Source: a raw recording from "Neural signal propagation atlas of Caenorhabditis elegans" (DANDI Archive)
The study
The authors activate single head neurons of C. elegans with light, one at a time, while imaging calcium across the head, to measure how activity passes between neurons and compare this with the anatomical wiring.

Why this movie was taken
It is a 59 s excerpt of one of many recordings made to build the collection, not chosen for its content. Worm 21 is an awake, immobilized L4 larva, wild-type background (AML462), with nuclear GCaMP6s (brighter with more calcium) and the light-activated actuator GUR-3/PRDX-2 throughout its neurons. Small spots are neuronal nuclei; much larger blobs are probably not neurons. Left: fluorescence. Right: change from the first 7 s, orange up, blue down, saturating at ±60%, each frame averaged with the one before. A ring marks the two-photon aim from 3 s before a pulse and is red during it: OLLR at 7.3–7.8 s, an unidentified neuron at 38.1–38.6 s. Each frame is a maximum projection of about 25 planes, 2 volumes/s, so depth is lost. Motion and bleaching are uncorrected: movement gives paired orange and blue edges, and a flash only during a pulse can be laser artefact. Scale and orientation are not recorded.

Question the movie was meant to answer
Does calcium change in the targeted neuron or in other neurons around each stimulation, and if so where, when and in which direction?

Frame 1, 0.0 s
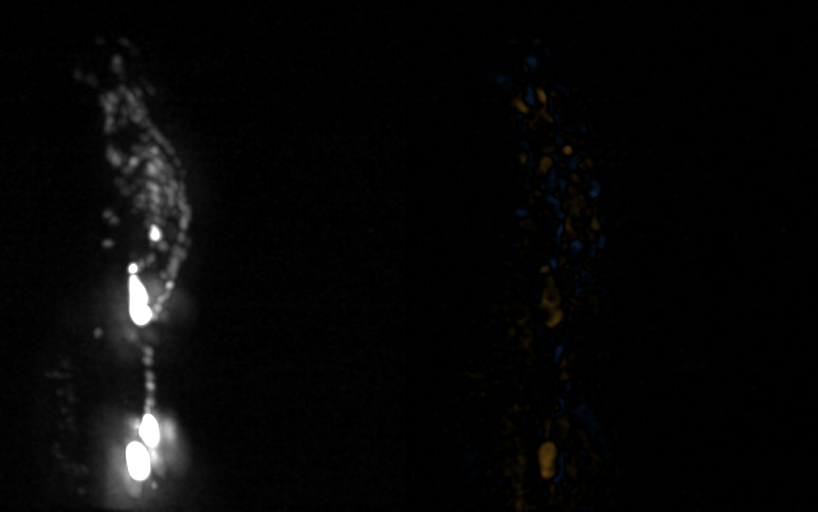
The head nervous system of this L4 worm is near its resting baseline, before any stimulation. Each small spot is a neuronal nucleus in which GCaMP6s reports calcium. The nuclei crowd into the head ganglia, and a single file running away from them is probably the start of the ventral nerve cord. The much larger, saturated bodies are probably not neurons; gut or scavenger cells are plausible.

In C. elegans generally, most neurons signal with graded voltage changes. Depolarization opens voltage-gated calcium channels, and activity spreads through chemical synapses, gap junctions and diffusing neuropeptides. Nuclear calcium follows that of the cell body with some delay and smoothing.

The experiment will use GUR-3/PRDX-2 to depolarize one cell, first OLLR, a lateral sensory neuron of the nose known from other work to be mechanosensory and glutamatergic, then test whether it and other neurons rise or fall.

For now, the change map shows only weak, scattered increases and decreases among the ganglia, with no coordinated wave. Some may be spontaneous activity in an awake animal, but adjacent opposite-signed patches suggest slight movement. The mild excess in the large bodies could be early bleaching, since this frame belongs to the baseline itself.

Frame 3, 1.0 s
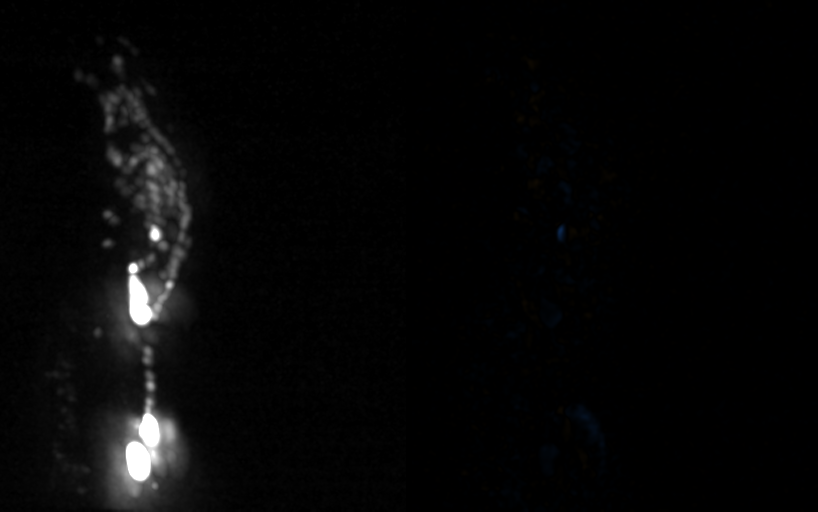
The head ganglia stay at rest, with no stimulus yet and no nucleus or group of nuclei showing a sustained calcium change. The scattered rises and falls of the first frame fade together across ganglia, nerve cord and large bodies, and almost all are gone by 1.0 s. Neurons that had really been active would be expected to recover at different rates, and nuclear GCaMP6s generally takes a second or more to lose its signal. A small shift of the animal, or the recording settling at its start, is therefore more likely than synchronized quieting.

The large bodies also go from a mild excess to slightly below their baseline mean, too early for steady bleaching over the 7 s baseline, so my earlier bleaching suggestion now looks weak.

One bright nucleus behind the main ganglia shows a faint decrease along one side only, which fits slight displacement better than falling calcium. This quiet state is a useful reference for the OLLR pulse.

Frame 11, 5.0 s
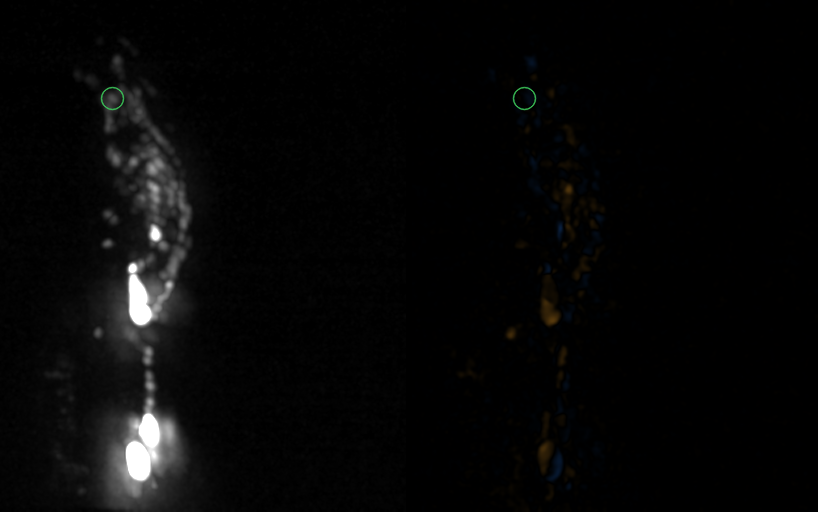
The OLLR neuron is still unstimulated, and the wider nervous system shows no coordinated calcium event. The awake worm instead makes small movements despite being immobilized. The bright nucleus behind the main ganglia brightens on one flank and dims on the other from 3.0 s, then loses that gain by 5.0 s. This supports the earlier reading that its one-sided decrease was displacement.

By 5.0 s the nerve-cord nuclei carry similar paired edges while the bright nucleus no longer does, so the body probably flexes locally rather than sliding as one piece. Weak muscle contraction or pharyngeal pumping could do this.

The isolated nucleus beside the anterior large body rises as a whole at 5.0 s, as a real calcium rise would. However, it and that body both dimmed slightly at 3.5 s and brighten together now, so a shared shift in depth is more likely. OLLR, now targeted, shows no clear change, but modest later responses must be judged against this movement.

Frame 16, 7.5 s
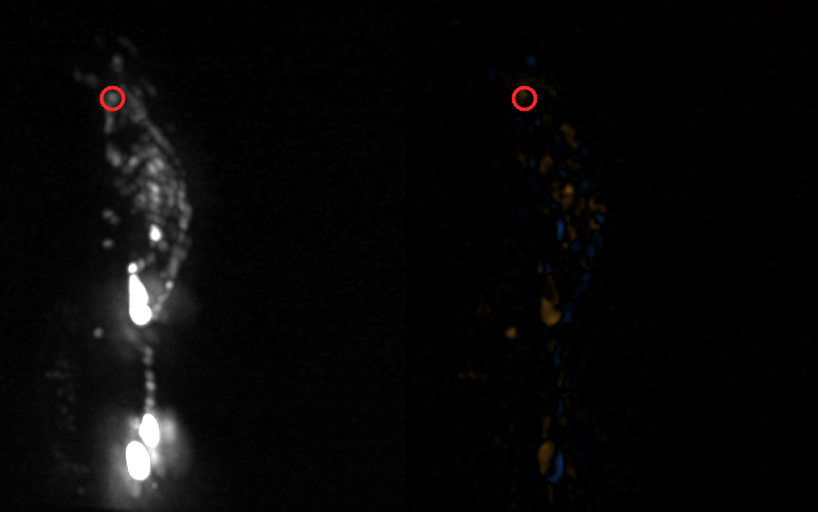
OLLR is now receiving its light pulse, which should activate GUR-3/PRDX-2 and depolarize the cell, opening calcium channels. Its nucleus is about a fifth brighter at 7.5 s, but this is not yet evidence of calcium: a patch of otherwise dark tissue just beside it also glows, several-fold brighter than before, and the whole field carries a faint haze, so laser light reaches the image. The gain after the pulse is the real test; nuclear calcium should lag and outlast the light.

The scattered changes elsewhere are not OLLR's doing. They nearly vanish by 5.5–6.0 s, then return before the pulse in much the same arrangement as at 5.0 s. The body is probably rocking between similar postures, perhaps through weak muscle contraction. The isolated nucleus brightens and dims with its neighbouring large body again, within half-second steps faster than GCaMP6s usually decays, which strengthens the depth-shift reading.

The bright nucleus looks dimmer along one flank, but it sits where it began. The brief twitches at 3.0 and 4.0 s fall inside the reference period and raise that flank's reference level, so its rest position now reads as a loss. No downstream response is evident yet.

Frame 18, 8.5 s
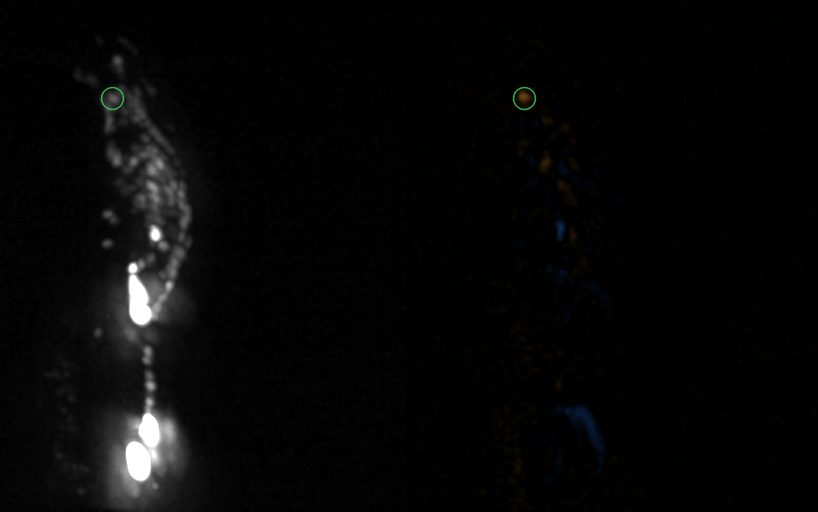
OLLR brightens sharply at 8.0 s, but much of this may be laser light rather than calcium. Its nucleus is about half again as bright as at rest in the 8.0 s volume, yet a faint haze over the whole field shows that the pulse still touches this volume. One volume later, with the haze essentially gone, OLLR is only about 15% above baseline, roughly twice its usual flicker. The stronger gain on the map at 8.5 s is largely carried over by averaging with 8.0 s. GCaMP6s in a nucleus would not lose most of a real signal in half a second, so a brief artefact on top of a small calcium rise, from GUR-3/PRDX-2 depolarization opening voltage-gated channels, is the most cautious reading.

The other ganglia show no new rise that follows OLLR. Their mixed changes shrink as the body settles, and the isolated nucleus and its neighbouring large body lose their gain together, again favouring a depth shift. One bright nucleus among the anterior ganglia is about a tenth fainter at 8.5 s; it already dipped slightly at 5.5–6.0 s, before the pulse. The halo beside the posterior large bodies dims along an arc, probably altered out-of-focus light.

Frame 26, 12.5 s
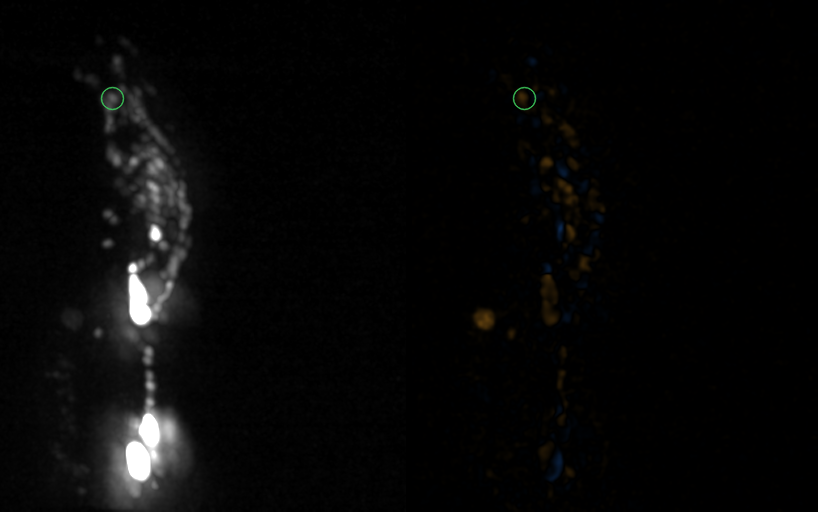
OLLR has lost the sharp peak but not quite all of its gain: from 8.5 to 12.5 s it averages about a tenth above baseline. A sustained remainder suits GCaMP6s better than the half-second peak did, so a small evoked calcium rise remains possible. The excess is close to the nucleus's ordinary flicker, and a few unstimulated nuclei drift up as much, so it is not secure.

A bright nucleus among the anterior ganglia fades steadily, to about 15% below baseline by 12.5 s, without shifting. It is the clearest neuronal fall so far, and inhibition downstream of OLLR could do this. However, its decline seems to start slightly before the pulse, so falling spontaneous activity is at least as likely. Most other nuclei keep their brightness, which argues against bleaching.

A large, dim round body beyond the isolated nucleus is barely evident at 12.0 s and brighter throughout at 12.5 s. It is probably not a neuron. The isolated nucleus and anterior large body brighten with it after dimming together earlier, so a shift in depth could have brought it into the imaged volume; a calcium rise there remains possible if the gain persists.

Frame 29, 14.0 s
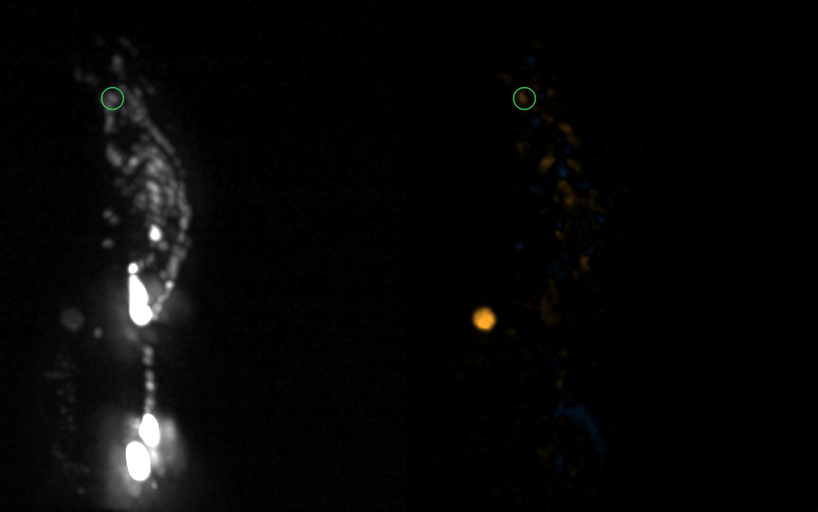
The large round body beyond the isolated nucleus is probably undergoing a real calcium rise, which corrects my earlier preference for a depth shift. It climbs from near its resting level at 12.0 s to about four times that level by 13–14 s, as a whole, with a fixed outline and no dim flank. Meanwhile the isolated nucleus and anterior large body lose most of their gain by 13.0 s, so they no longer move together with it. A purely local displacement in depth is not excluded.

The build-up over about two seconds suits calcium filling a large compartment. It is about twice as wide as a neuronal nucleus, which suggests a non-neuronal cell, and gut is one guess: in other work, intestinal calcium rises rhythmically during the defecation cycle. The onset, over four seconds after the pulse, rules out laser light, but a single trial cannot link it to OLLR.

OLLR stays modestly above baseline, by roughly 10–20% on average, still within reach of its flicker. The bright nucleus in the anterior ganglia keeps fading, now nearly a fifth below baseline. The other ganglia show mixed, movement-like changes and no convincing new rise.

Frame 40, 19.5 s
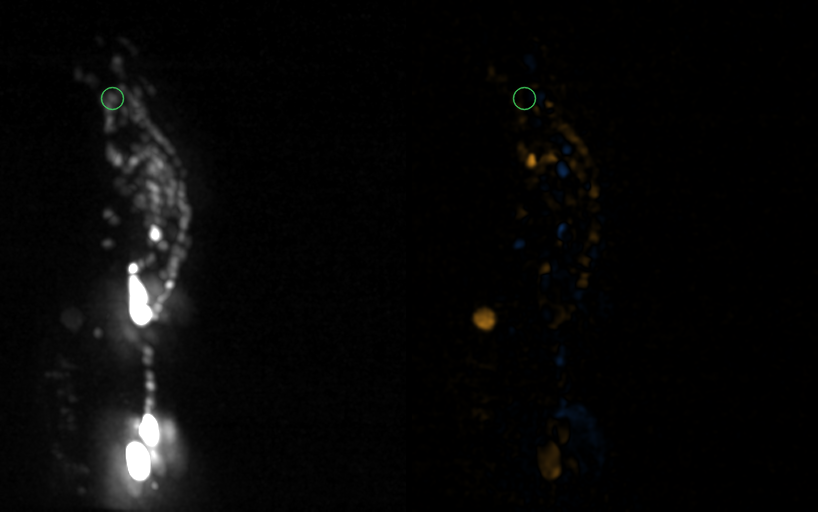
The large round body is now clearing its calcium slowly, the second half of a single transient: it stays high to about 17 s, then falls evenly to a little under two-thirds of its peak gain by 19.5 s. Meanwhile the saturated large bodies swing between dimmer and brighter several times, and the round body follows none of these swings. A real calcium rise in this probably non-neuronal cell is therefore more likely than movement, and slow pumping of calcium out of the cell or back into stores could set the decline.

In the anterior ganglia, one nucleus shows the first convincing neuronal rise. It creeps up from about 14.5–15.5 s, jumps between 17.0 and 18.0 s and reaches about 45% above baseline at 19.0 s, brightening as a whole in a fixed position. This long after the pulse, it looks more like spontaneous activity than fast transmission from OLLR, though slow peptide signalling is possible. The nearby fading nucleus also stays in place and is now roughly a quarter below baseline; its steady slope suits falling calcium better than displacement. OLLR's modest gain fades to baseline by 19.5 s.

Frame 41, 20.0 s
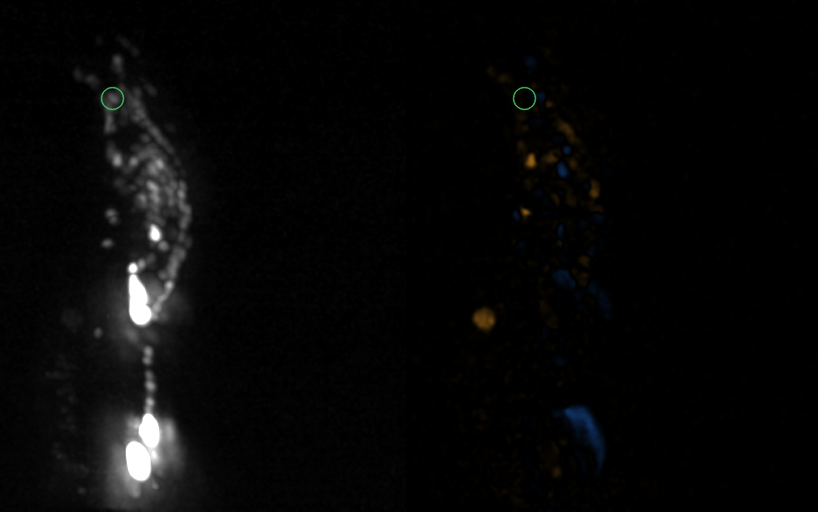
The large round body takes its biggest single step down: its gain nearly halves between 19.5 and 20.0 s, evenly across its area, while its outline stays in place. The map shows a smaller drop because it averages the two moments. Calcium clearance continues, but a step this abrupt after a slow decline may also contain a small depth shift.

The surrounding tissue shifts in the same half second, which supports that. The posterior large bodies lose most of their gain, and the halo beside them dims more strongly along an arc, with fainter dimming beside the anterior large body. Because these broad areas change together and too quickly for GCaMP6s decay in many cells, a small flexing or depth shift that alters out-of-focus light is more likely than falling calcium. A small nucleus at the edge of the ganglia now has a bright and a dim side, which also suggests displacement.

The anterior candidate neuron keeps a somewhat weaker gain, so spontaneous activity remains plausible. OLLR stays near baseline.

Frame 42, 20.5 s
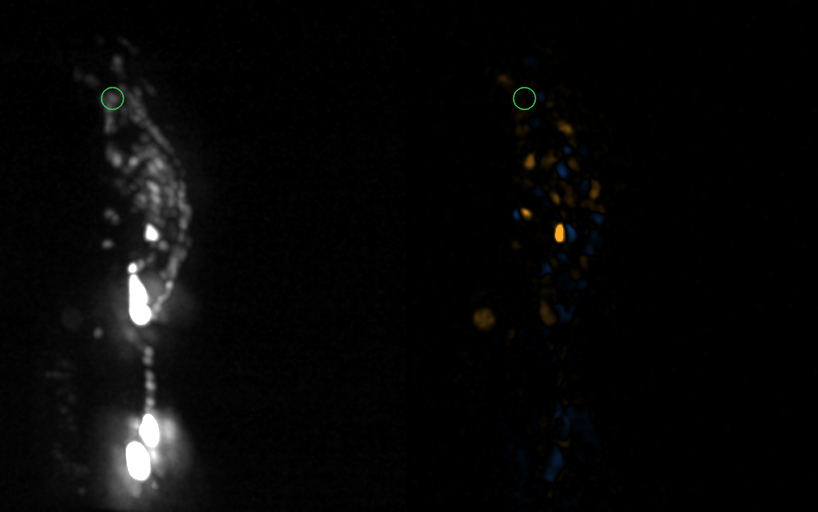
The worm flexes sideways around the main ganglia, and this movement, rather than new neuronal activity, produces the strongest change so far. The bright nucleus behind the ganglia visibly shifts, with a saturated gain on its leading side and a loss on its trailing side. The anterior large body carries a weaker pair in the same direction, as do several ganglion nuclei. Weak body-wall or pharyngeal muscle contraction could be the cause. A calcium rise in the bright nucleus cannot be excluded, but this half-second gives no need for one. The halo by the posterior bodies loses most of its dimming, again too quickly for many cells to recover calcium together.

The large round body stays in place and holds the level it reached at 20.0 s; its further fading on the map is that earlier step carried over by averaging. That it neither shifts nor changes during the flexion keeps its transient distinct from this movement.

The anterior candidate neuron keeps its gain at a slightly lower level, and its own position does not change, although its neighbours' movement calls for caution. OLLR stays near baseline.

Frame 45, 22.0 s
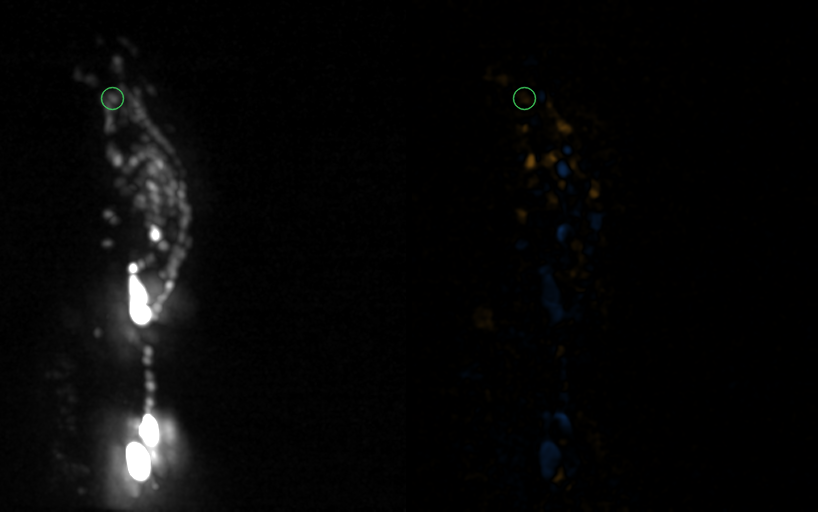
The worm relaxes from its brief sideways flexion, and the large round body nearly finishes clearing its calcium. The bright nucleus behind the ganglia is back in its usual place by 21.0 s. Its saturated gain still shows then only because each map frame is averaged with the one before, and by 21.5 s only the old dim flank remains. GCaMP6s could not switch off that fast, so this was a muscle-driven twitch, not neuronal firing.

The round body declines evenly to a faint trace by 22.0 s, about ten seconds after its rise began. A single slow transient in a probably non-neuronal cell still fits best. The anterior and posterior large bodies dim together, more likely from a depth shift or bleaching than from a shared calcium fall.

The anterior candidate neuron declines through both flexion and recovery, keeping roughly half of its peak gain. That gradual decay over seconds, in a nucleus that stays in place, is how GCaMP6s would report a calcium transient ending, and is unlike the twitch. OLLR flickers at 21.5 s and fades, so it shows no clear late response.

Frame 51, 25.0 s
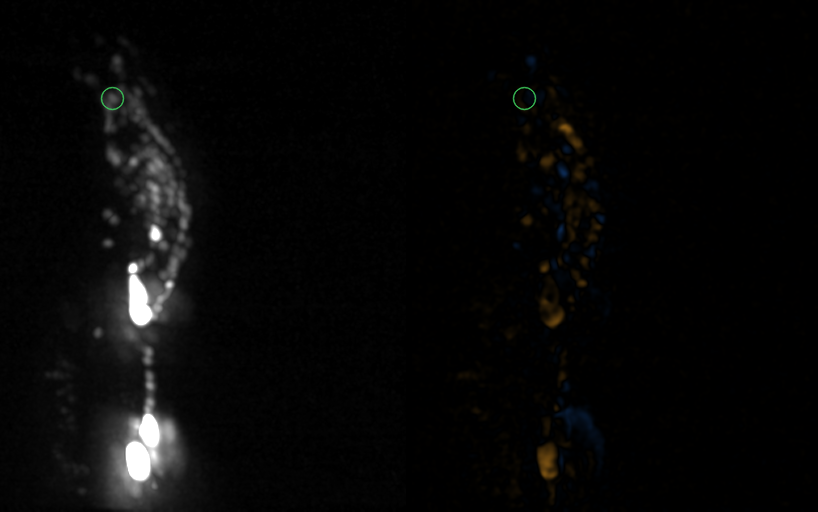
The large round body has finished clearing its calcium: its gain fades evenly to almost nothing by 23.0–23.5 s, and it stays near baseline as the surrounding tissue moves again. A single transient lasting about eleven seconds remains the best reading for this probably non-neuronal cell.

The anterior candidate neuron completes its own transient, returning close to baseline at 24.0 s after about five seconds of gradual decline from its 19.0 s peak. Because it faded smoothly in place, a calcium transient, probably spontaneous, is more likely than displacement. As it ends, a small nucleus at the edge of the ganglia begins to rise from about 24.5 s and is about a third above baseline at 25.0 s; the nucleus touching it does not rise with it. A patch farther forward, bright at 20.5–21.5 s and weaker at 22.5–23.5 s, strengthens again from 24.0 s; it could be another active neuron, though movement may modulate it.

The worm probably shifts posture from 24.0 s. The anterior large body brightens from its rear end and a posterior one follows, while the halo dims along its arc again. This recovery argues against bleaching for the dimming at 22.0 s. OLLR stays near baseline, with no late response.

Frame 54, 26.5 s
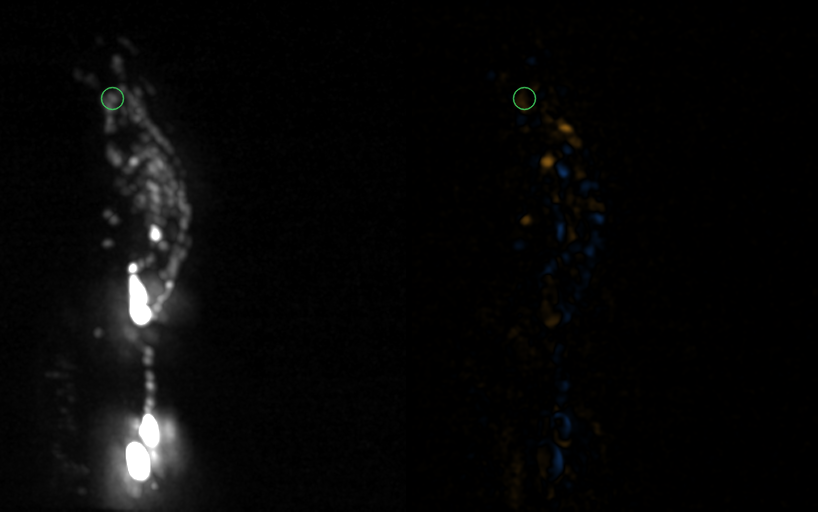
The worm settles out of its posture shift, while a small nucleus at the edge of the ganglia sustains a rise that looks like real calcium. It is about 40% above baseline by 26.5 s, still in place and still unmatched by the nucleus touching it, so a shift of the tissue is a poor explanation and spontaneous neuronal activity a good one.

Between 25.0 and 26.0 s the posterior large body swaps a gain across its whole area for a loss along one flank, and the halo's arc of dimming vanishes. The nucleus at the front of the anterior large body flips from gain to loss, and the nearby ganglion and cord nuclei dim together. So many cells would not lose calcium at once this quickly, so a lateral and depth shift, perhaps from relaxing muscle, fits better. Little changes there by 26.5 s.

The forward patch keeps its gain through this shift, and a nucleus just behind it strengthens by 26.5 s, which suggests raised calcium in both. The dim nucleus beside the second is the one that has been fading since about the time of the first pulse. About 19 s after that pulse, none of these rises can be tied to OLLR, whose own faint gain at 26.5 s is within its earlier flicker.

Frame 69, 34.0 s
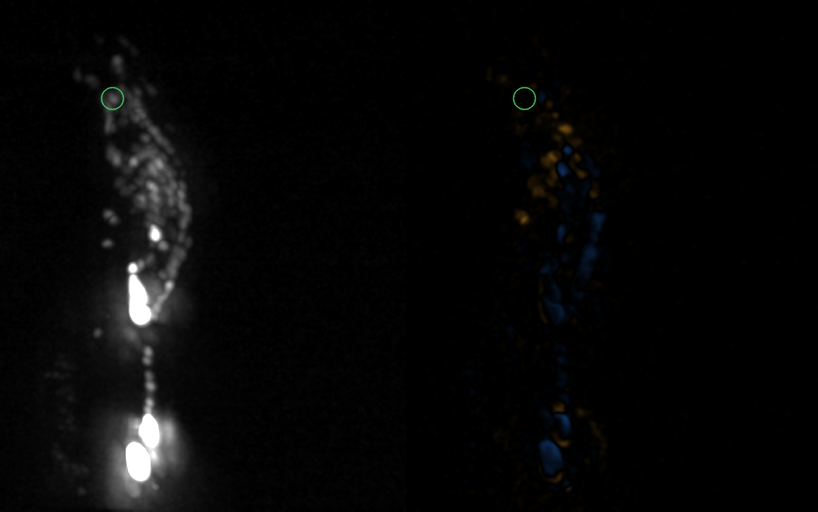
Two neurons change calcium in place while the worm rocks between a few postures. The small nucleus at the edge of the ganglia peaks about 50–60% above baseline at 27.5–28.0 s and stays roughly 30–50% up through 34.0 s. The first anterior candidate, at baseline after its transient, drops abruptly by about a tenth between 31.0 and 31.5 s and stays low. Neither follows its neighbours, so spontaneous activity is the likelier cause.

Much of the remaining change follows movement. The anterior large body and the isolated nucleus beside it brighten together at 28.0 and 33.0 s and dim together at 30.0 s, reversals faster than shared calcium swings would allow, probably from weak muscle contraction. The forward patch and the nucleus behind it are strongest at 28.0 and 33.0 s and weaken at 30.0–31.5 s, in step with posture, but never quite vanish, so modestly raised calcium remains possible. Part of the curved row of nuclei behind the ganglia has dimmed gradually since before 25 s and dips further at 34.0 s; the slow part suggests falling calcium or tilting, the dip movement.

OLLR stays near baseline, and the round body has no second transient. If it is gut, that is unsurprising, since defecation cycles last about 50 s [PMC9374441].

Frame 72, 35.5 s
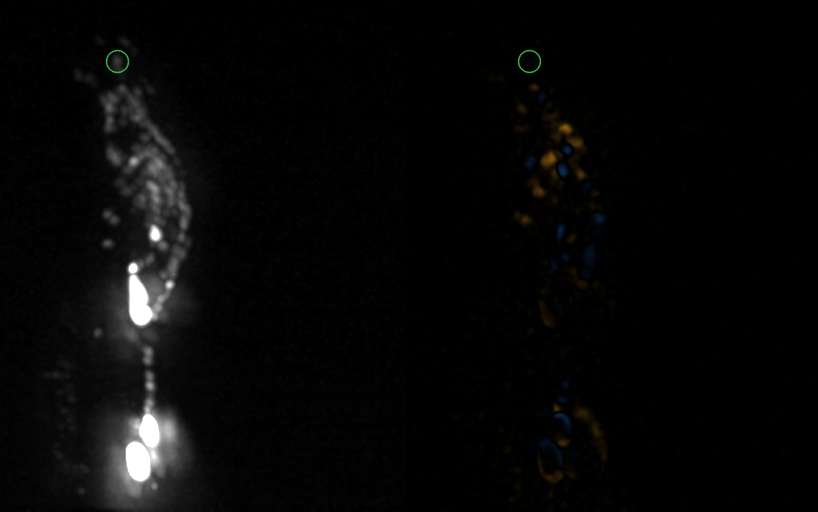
The second target, an unidentified neuron ahead of OLLR at the front of the head, is now aimed at but still about 2.6 s from its light pulse. Its dim nucleus shows neither gain nor loss at 35.5 s, so it enters the trial near baseline, and OLLR has also stayed there.

Around them the worm partly reverses its last posture shift. The anterior large body loses most of its dimming by 34.5 s and gains faintly along one edge at 35.5 s, while the row of nuclei behind the ganglia recovers only in part. That half-second change fits displacement better than relief from inhibition.

Several neurons enter this trial away from their starting levels. The edge nucleus remains roughly 25–35% up, and the forward anterior nucleus holds its gain. The nucleus that has faded since the first trial stays low, and so does the first anterior candidate, now below the level it had before its transient. These cells keep their positions, so lasting calcium differences are more likely than displacement. The second candidate weakens at 34.5 s and strengthens by 35.5 s, again with posture. These patterns precede the pulse and must not be credited to the new target.

